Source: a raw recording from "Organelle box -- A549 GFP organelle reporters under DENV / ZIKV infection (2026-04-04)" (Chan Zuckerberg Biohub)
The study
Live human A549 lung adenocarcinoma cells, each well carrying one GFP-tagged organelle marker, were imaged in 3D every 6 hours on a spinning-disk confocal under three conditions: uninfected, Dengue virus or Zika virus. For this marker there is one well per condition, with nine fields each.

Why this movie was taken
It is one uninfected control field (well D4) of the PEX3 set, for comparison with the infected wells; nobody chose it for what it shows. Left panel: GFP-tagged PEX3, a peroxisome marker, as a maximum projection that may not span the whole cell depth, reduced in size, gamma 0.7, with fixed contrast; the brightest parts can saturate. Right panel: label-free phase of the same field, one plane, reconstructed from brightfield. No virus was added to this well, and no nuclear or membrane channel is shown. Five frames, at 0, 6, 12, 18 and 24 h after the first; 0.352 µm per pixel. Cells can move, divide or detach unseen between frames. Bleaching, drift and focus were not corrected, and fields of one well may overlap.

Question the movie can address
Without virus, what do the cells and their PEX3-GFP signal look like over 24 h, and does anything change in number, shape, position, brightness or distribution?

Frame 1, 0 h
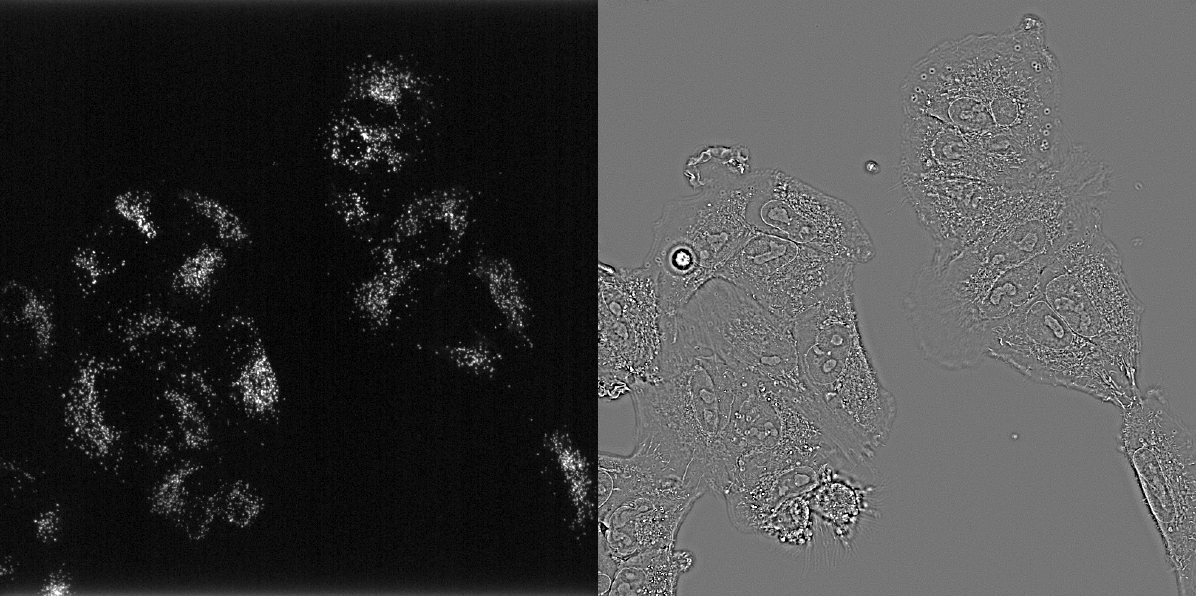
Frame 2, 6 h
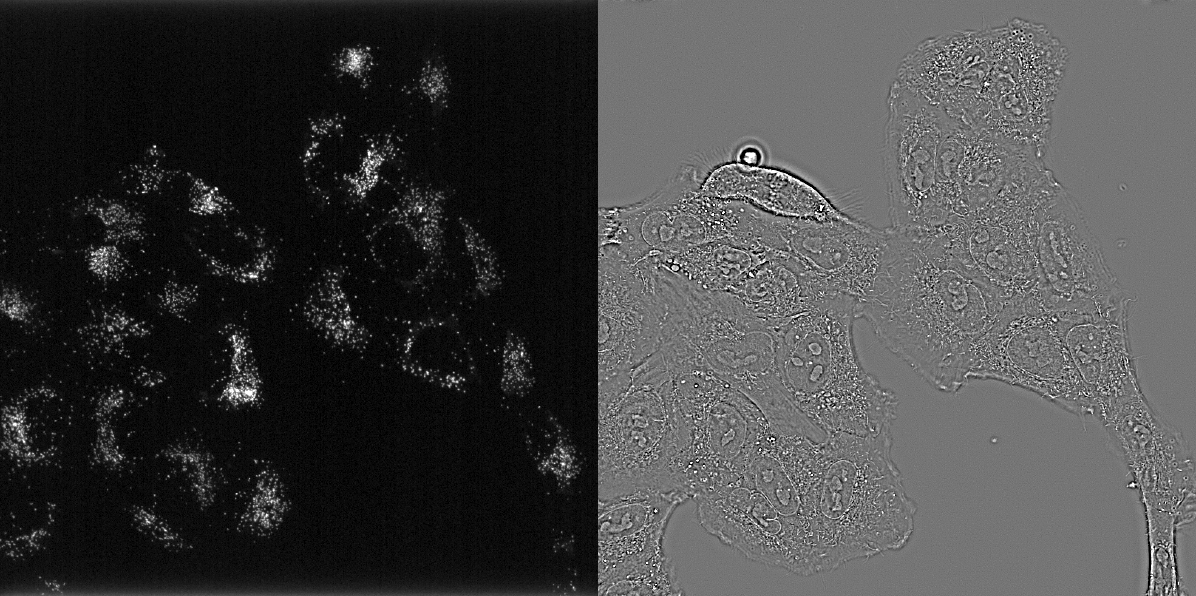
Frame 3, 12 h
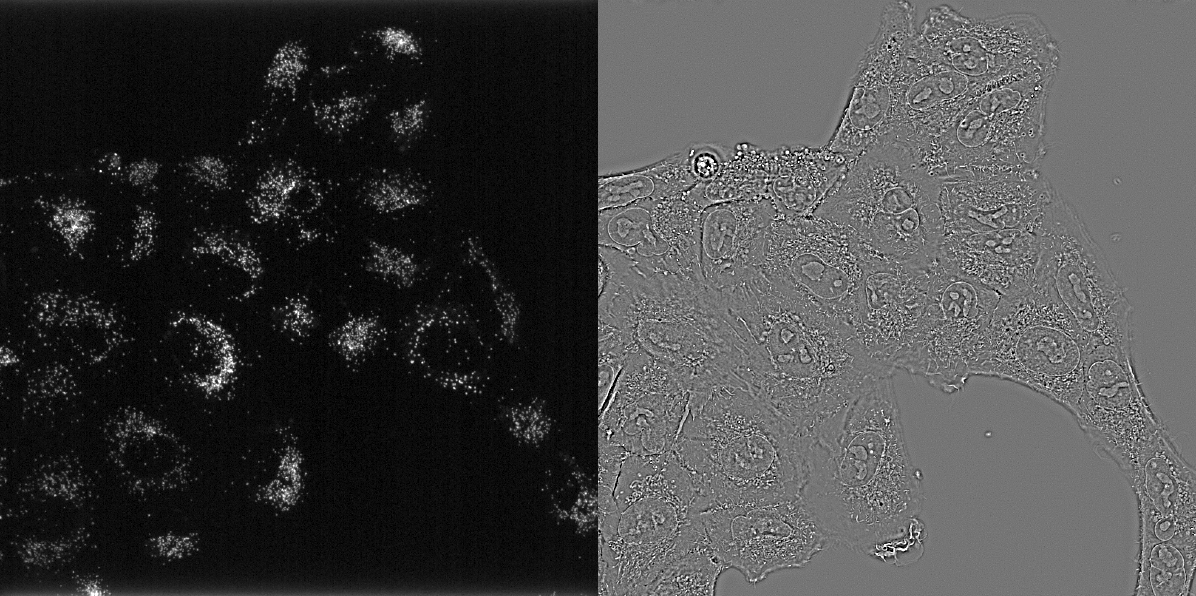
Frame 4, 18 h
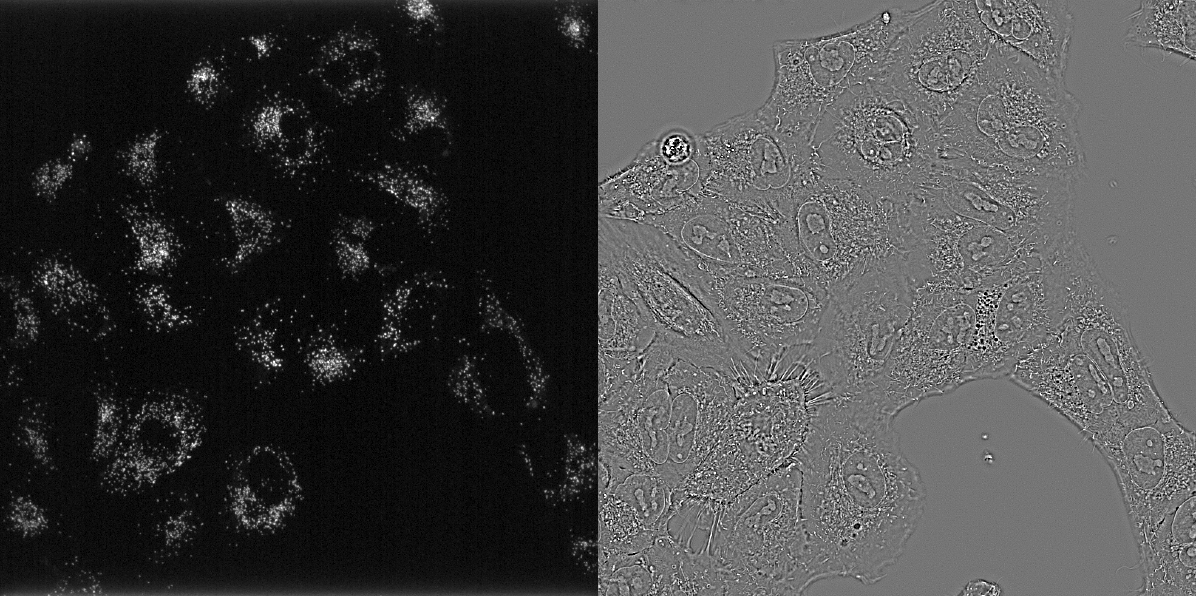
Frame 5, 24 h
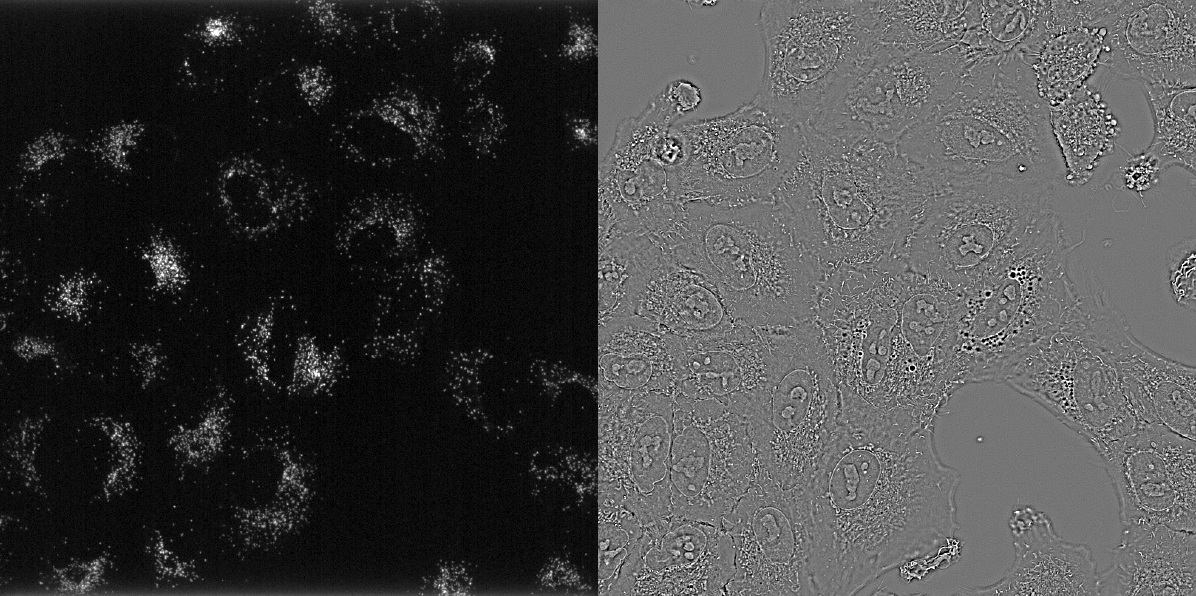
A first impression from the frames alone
Round vesicles build up in a local patch of neighbouring uninfected cells. Seen: at 18 h a tight group of round bodies, darker than cytoplasm, packs the space between two nuclei. By 24 h many such vesicles surround several nuclei in adjoining cells, while most of the sheet has none. Inference: the patchiness suggests a shared lineage, a local stress or contact-dependent spread rather than a well-wide medium effect. The patch borders the tissue span that bridges the gap, so stretch or membrane turnover is one possible trigger. The dark contrast favours fluid-filled endolysosomes or macropinosomes over lipid droplets, but one phase plane cannot settle this. It matters as a control because similar vesicles in infected wells could be mistaken for a viral effect.

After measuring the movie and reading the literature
Dark vesicles fill a few neighbouring uninfected cells
After 24 hours of filming, 4 of 28 marked lung cancer cells in one virus-free view, all close together, held many small dark vesicles, which are probably filled with fluid but have not been identified.

What the vesicles are and why they appear could not be tested: there is one phase plane, no lipid, lysosome or fluid marker, and no frames between the 6 h steps.

What is seen is clear. At 12 h the area above the lower gap looks ordinary. At 18 h a tight group of black round bodies lies between two nuclei. At 24 h, 4 of 28 hand-marked cells hold such bodies, three adjoining and one just to the right; the other 24 have none that I could see. The bodies are about 0.9 µm across, up to about 2 µm by eye, with a black centre and bright rim. A dark-minus-bright map picks out the main patches at 18 and 24 h and nothing at 12 h, but it misses the right-hand cell and also picks up debris. PEX3 is not enriched at the vesicles.

Most simply they are less dense than cytoplasm, as fluid-filled endolysosomes or macropinosomes would be: nucleoli in the same cells are bright, a related phase reconstruction keeps dense nucleoli positive through focus, and structures beside the vesicles are sharp. This is inference. The image is a single plane, not a projection, but its edge enhancement, clipping and focus height could turn a lipid droplet dark. Bright bodies are common in the patches too, field 6 has bright and dark bodies side by side, and one region of field 1 goes from bright to dark bodies. A549 cells form lipid and lamellar bodies in long culture. I put fluid vesicles at 60% and lipid at 30%.

The four cells are closer together than chance would place them (p = 0.003) and marginally nearer a free edge (p = 0.04), both post hoc in one field. Weaker examples occur in 3 of 3 other control fields of the same well: two adjoining cells in field 1, one clear cell in field 3, small groups in field 6. They are mostly late, but field 1 has an isolated dark body at 0 h. Clustering was not tested there. Stretch, lineage and spread remain untested; a shared time-dependent factor with unequal response is equally possible.

The nearest paper opened is a review stating that cultured animal cells can vacuolate spontaneously. Only this one grouping remains as new. The practical point is narrow: such cells can occur in an uninfected well, so finding one in an infected well is not by itself evidence of virus. I do not claim equal frequency; crude dark-blob counts rose more in the two infected fields opened. The full phase stack and the LAMP1 and PNPLA2 lines of the archive could settle identity.

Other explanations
1. Lipid droplets or lamellar bodies that look dark because of their height relative to the plane, about 30%. For: field 6 at 18 h has bright and dark bodies side by side, and a region of field 1 has bright bodies at 0-6 h and dark ones at 24 h; A549 cells make lipid droplets and lamellar bodies in long culture. Against: sharp structures beside the main patch and consistent dark sign there; nucleoli stay positive through focus in the QLIPP work. The z-stack test could not be run.
2. Other low-density compartments (swollen ER or mitochondria), or early toxicity from light or a dying neighbour, about 10%. For: appears after repeated imaging. Against: cells stay flat with intact nuclear outlines at 24 h; no later frames exist.
Patchiness, judged separately. Stretch or free edge: weak; p = 0.04 in one field is inflated by neighbours, and by eye the field 3 cell and field 1 pair are not at an edge in view, though edge distance was not measured there and the field 1 pair is near the image border. Shared lineage: not tested; no tracking. Contact-dependent spread: one group at 18 h and four cells at 24 h fits it, but independent onset fits equally. Well-wide time-dependent factor with unequal response: allowed by late examples in 4 of 4 control fields, not shown; the first reader was too quick to set it aside.

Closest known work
Nearest: PMC5342458 (opened, passages), a review saying that vacuolation of animal cells in culture can arise spontaneously or after inducers, and can be transient. Same: vacuolation without virus. Differs: it speaks of giant vacuoles; the passages read give no neighbourhood pattern.
PMC4329815 (opened, passages): review of macropinosome-derived, phase-lucent vacuoles; macropinocytosis is constitutive in many transformed cells. Differs: large induced vacuoles with death.
PMC9267113 (opened, passages): A549 cells with drug-induced, fluid-filled macropinosome vacuoles. Differs: drug.
PMC5085087 (opened, passages): A549 in long Ham's F12 culture show vesicles of uniform size, lipid droplets, then multilamellar bodies (54.9% of cells by EM). Differs: weeks of culture, lipid content.
PMC7431134 (opened, passages): phase reconstruction, bears on contrast sign; no vesicle patch.
PMC6922317 (opened, passages): label-free lipid droplets and induced lipid-rich endocytic structures as clear refractive-index signals.
Left as new: only one instance of grouping (4 cells, one field) in uninfected A549.

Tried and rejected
First blob detector missed the visible 18 h patch and was discarded. The retuned cluster detector found the main patches but also debris, rounded cells and dying cells in the Zika field, and missed field 1.
Raw dark-blob counts, 0 to 24 h: field 8 71 to 116, field 1 74 to 81, field 3 95 to 115, field 6 87 to 105, DENV 4 54 to 152, ZIKV 4 34 to 186. They rise more in the two infected fields, which goes against saying the dark-body signal is the same with and without virus; but they mix edges, texture, dead cells and cell cover, so no comparison is drawn.
GFP cross-correlation found no overlap between control fields (maximum 0.25; self-test with about half overlap 0.61), but smaller overlaps could be missed.
Not run: edge distance and clustering in the other fields, blind cell scoring, lineage tracking.

